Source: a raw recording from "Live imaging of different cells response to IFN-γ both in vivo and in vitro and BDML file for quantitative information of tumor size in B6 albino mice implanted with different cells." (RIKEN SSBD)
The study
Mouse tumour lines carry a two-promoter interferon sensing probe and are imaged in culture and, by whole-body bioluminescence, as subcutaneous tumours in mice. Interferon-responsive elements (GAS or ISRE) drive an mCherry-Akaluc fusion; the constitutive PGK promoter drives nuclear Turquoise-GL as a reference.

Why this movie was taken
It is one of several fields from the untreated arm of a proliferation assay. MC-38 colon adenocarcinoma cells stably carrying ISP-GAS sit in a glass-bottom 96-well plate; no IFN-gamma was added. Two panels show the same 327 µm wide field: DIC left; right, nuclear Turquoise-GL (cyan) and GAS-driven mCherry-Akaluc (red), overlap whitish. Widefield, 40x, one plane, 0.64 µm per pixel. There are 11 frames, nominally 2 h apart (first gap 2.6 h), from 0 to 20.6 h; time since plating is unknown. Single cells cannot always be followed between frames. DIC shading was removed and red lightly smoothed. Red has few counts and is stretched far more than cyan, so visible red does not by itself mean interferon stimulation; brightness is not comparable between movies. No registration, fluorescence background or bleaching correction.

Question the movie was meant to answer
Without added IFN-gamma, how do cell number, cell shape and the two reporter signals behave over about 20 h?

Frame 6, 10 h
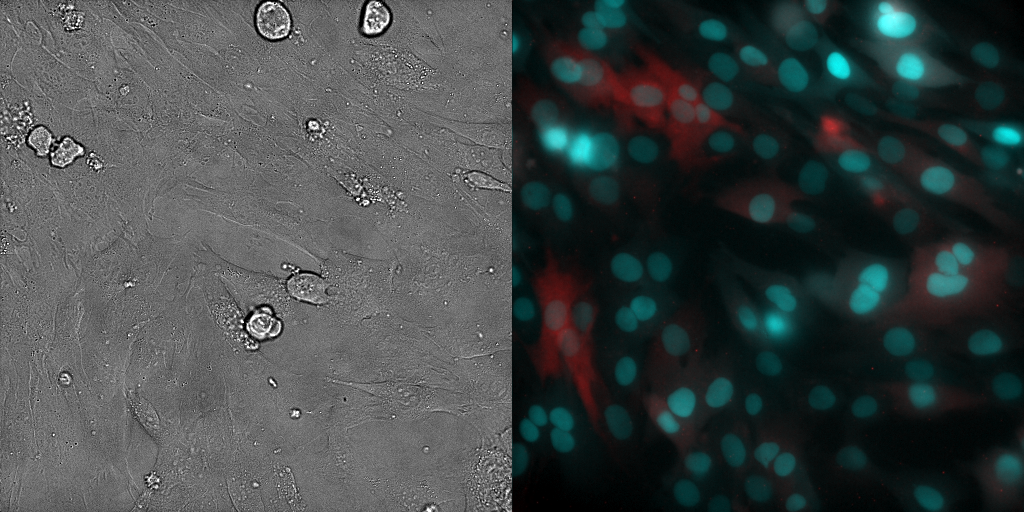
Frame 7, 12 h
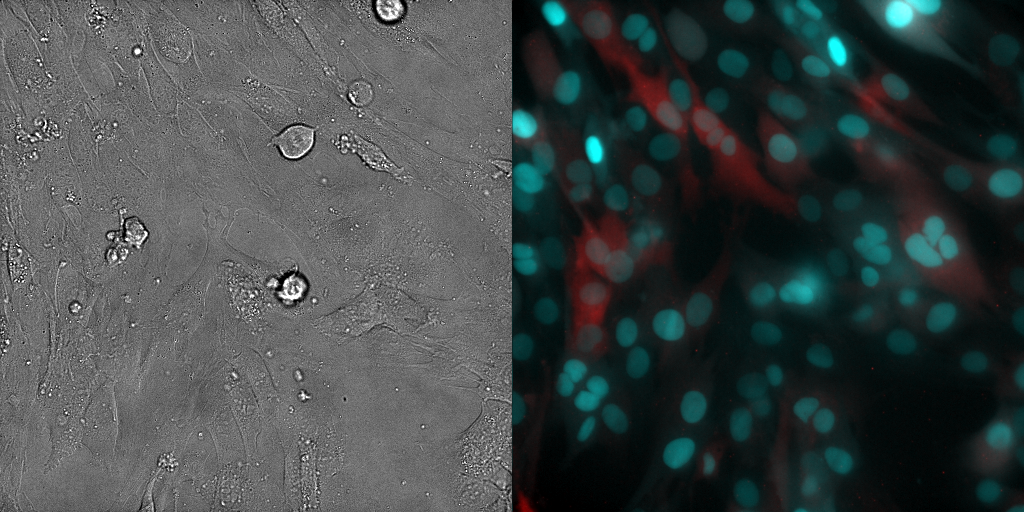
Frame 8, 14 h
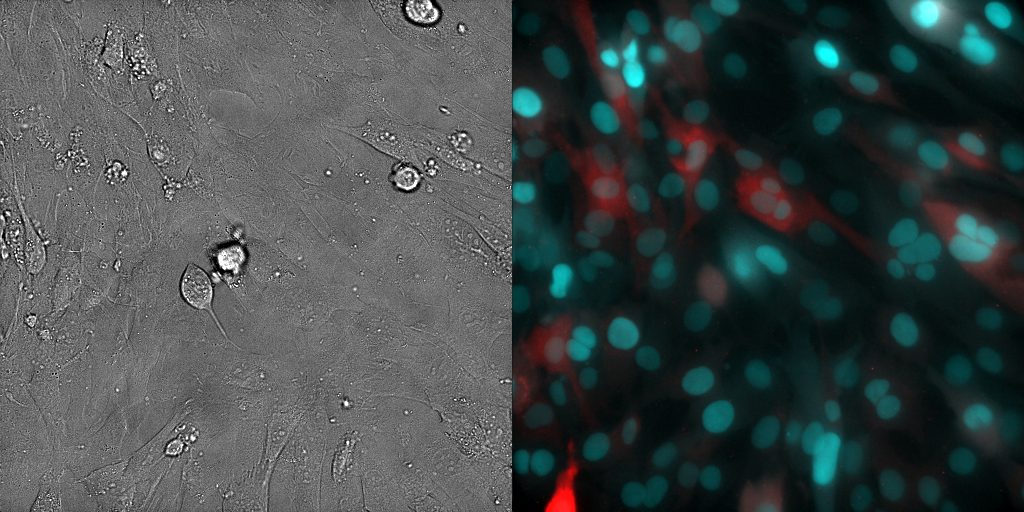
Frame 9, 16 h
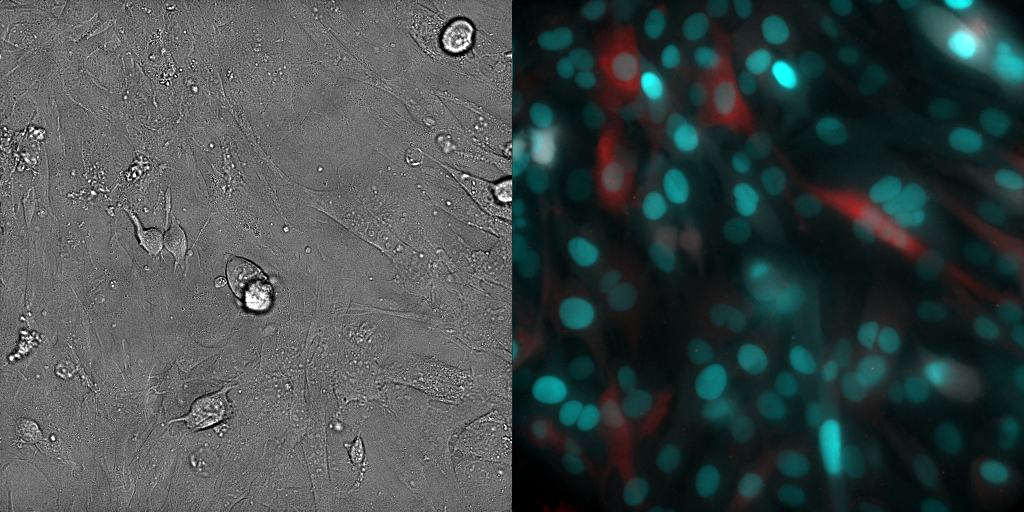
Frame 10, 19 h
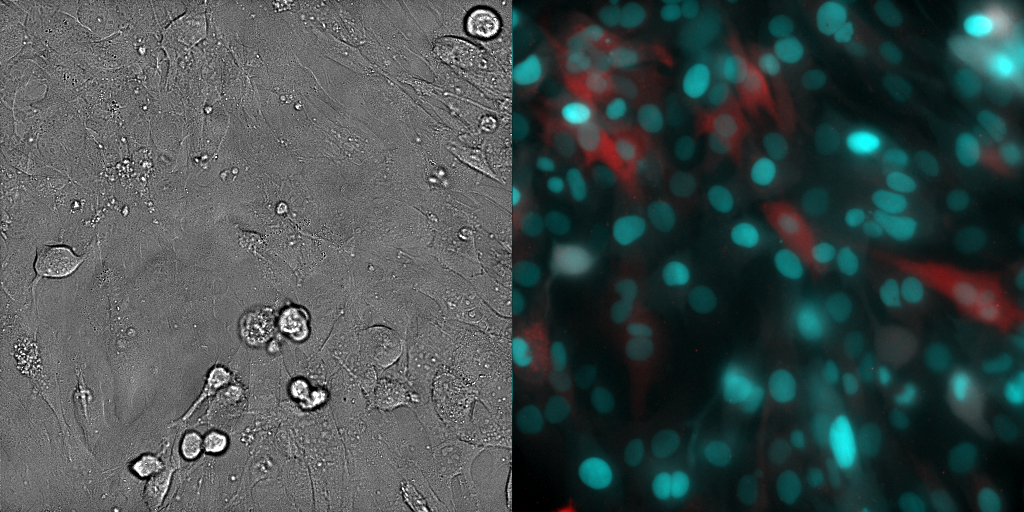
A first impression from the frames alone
A binucleate cell appears to become a four-nucleus cell without separating into daughters. Seen: two closely paired nuclei at 10 h give way near the expected place to three crowded lobes plus a small one at 12 h, then two large and two small smooth lobes at 14 h that remain recognisable to 21 h. Established: mitosis without cytokinesis, or chromosomes left off the spindle, can re-form several unequal nuclei. Inference: this may be a failed mitosis caught in the act, and its product stays attached for at least 7 h. Interphase nuclear lobulation or two overlapping cells could mimic it, because no rounded or envelope-less stage was seen in the 2 h gap.

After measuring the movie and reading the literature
Two-nucleus tumour cell probably re-forms nuclei without splitting
In an untreated mouse colon-cancer culture, one cell with two nuclei is probably replaced within two hours by a group of two large and two small nuclei that stays together, as expected if it went through mitosis but failed to split, although neither the mitosis nor a single shared cell body was seen.

What is not shown comes first. The link across the decisive 2 h gap could not be confirmed by registration, a single cell body around the final nuclei could not be proved, and no mitotic stage of the focal cell was sampled. The case is one event.

What is seen is still clear. A closely apposed, equally bright pair of nuclei lies beside a pink multilobed cell in frames 3 to 6, with a matching pair in frames 1 and 2. At 10.6 h the two nuclei are compact and bright. At 12.6 h, at a similar position beside the pink cell, there are three crowded lobes and one small nucleus; at 14.6 h, two large nuclei, one bilobed, and two small ones with thread-like specks between. A like-looking group is present to the end, though overlap and loss of the pink cell from view weaken the link at frame 9. A search that found the pair in frames 5 and 6 found no match in frame 7.

Does this look like mitosis? Total nuclear area went 544, 836, 1009 um2 over frames 6 to 8 and mean cyan fell 0.436, 0.274, 0.248, while isolated nuclei stayed at 259, 281, 288 um2 and 0.209, 0.202, 0.234. Growth and dilution are therefore specific to the group, as for nuclei rebuilding after division. But perinuclear cyan, which at first seemed to show envelope breakdown, rose in isolated nuclei in the same frame and is dropped. Lobulation without mitosis, crowded daughters and a wrong link all remain possible.

The pink neighbour may be a second case. It has two round nuclei at 0 h; a rounded two-bodied object with mixed colours lies there at 2.6 h; a flat multilobed pink cell follows at 4.6 h. Its summed cyan does not match well, 533, 758, 392, partly through blur and overlap, and cell death at 2.6 h is not excluded. In s33 one weak candidate leads to three nuclei; in s34 no origin could be traced.

The likely source paper counted Turquoise nuclei to measure proliferation; passages read do not mention multinucleation. The nearest paper opened filmed a multinucleated cell entering multipolar mitosis and collapsing into one multinucleated cell after chrysotile; furrow regression without treatment was filmed in sarcoma cells. Failed division is thus the best explanation, about 65%, and an ordinary one; the cause is untested. Imaging H2B with a membrane dye every few minutes would decide.

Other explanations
1. Wrong link: the pair left or died and another multinucleate cell moved in. About 17%. For: registration failed, cells move tens of pixels per interval, multinucleate cells are common here, the vector to the pink cell varies. Against: position and brightness relative to the pink cell at frames 6-8, no matching pair elsewhere in frame 7, no such group seen beside the pair in frame 6.

2. Division into daughters that stay crowded. About 10%. For: no membrane marker, faint red band at frame 7. Against: a like-looking group stays together about 8 h; no border seen at frame 8, weak test.

3. Interphase lobulation or fragmentation without mitosis. About 7%. For: no mitotic stage seen, no specific cyan leak, the pink cell's lobes change shape between frames. Against: both nuclei reorganise within one interval with group-specific growth.

4. Fusion or overlap. About 1%. For: overlap does occur in frame 9. Against: net cyan did not jump at frames 7-8.

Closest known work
PMC4891019 (opened at passages), the nearest: time-lapse of human LC-HK2 H2B-GFP cells in which a multinucleated cell entered multipolar mitosis, divided into four daughters and these fused into one multinucleated cell (Fig. 3C legend). Same: multinucleate start, mitosis, one multinucleate product. Differs: chrysotile-treated, chromatin marker, intermediate stages seen. What is left as new: only a probable example in untreated mouse MC-38, with weaker evidence.

PMC2669054 (opened): untreated myxofibrosarcoma NMFH-1, 83 multinucleation events against 342 normal divisions, by furrow regression; the described mother is mononucleate.

PMC3208627 (opened at passages): most cytochalasin-induced binucleate cells enter mitosis; p53 defects raise multipolar mitosis, including in mouse cells.

PMC6721694 (opened at passages): heat-stressed cells; polyploid cells from failed cytokinesis favour multipolar division.

Seen only as search results, not opened: PMC5355243, PMC13325660, PMC5438690. No MC-38 report was found in two searches.

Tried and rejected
Global registration by correlation and by voting on nuclear constellations: inconsistent. First automatic segmentation merged lobes and included neighbours; lobe counts come from enlarged images. Frame 9-10 totals are not used as growth evidence. Perinuclear cyan as a sign of envelope breakdown: rejected, because isolated nuclei rise in the same frame. Automatic cluster search: it missed the visible frame-7 group, so its negatives do not count. Search for a membrane border in stretched cyan and red: inconclusive. Binucleate precursor for the s34 clusters: none could be followed.

Could processing make this? The movie is one widefield plane, so overlapping cells are projected together and can look like one multinucleate cell; that is a real limit, seen in frame 9. Fixed display contrast and gamma do not split nuclei, and the red smoothing does not touch cyan. Two-hour sampling removes the decisive stages and allows a wrong link.

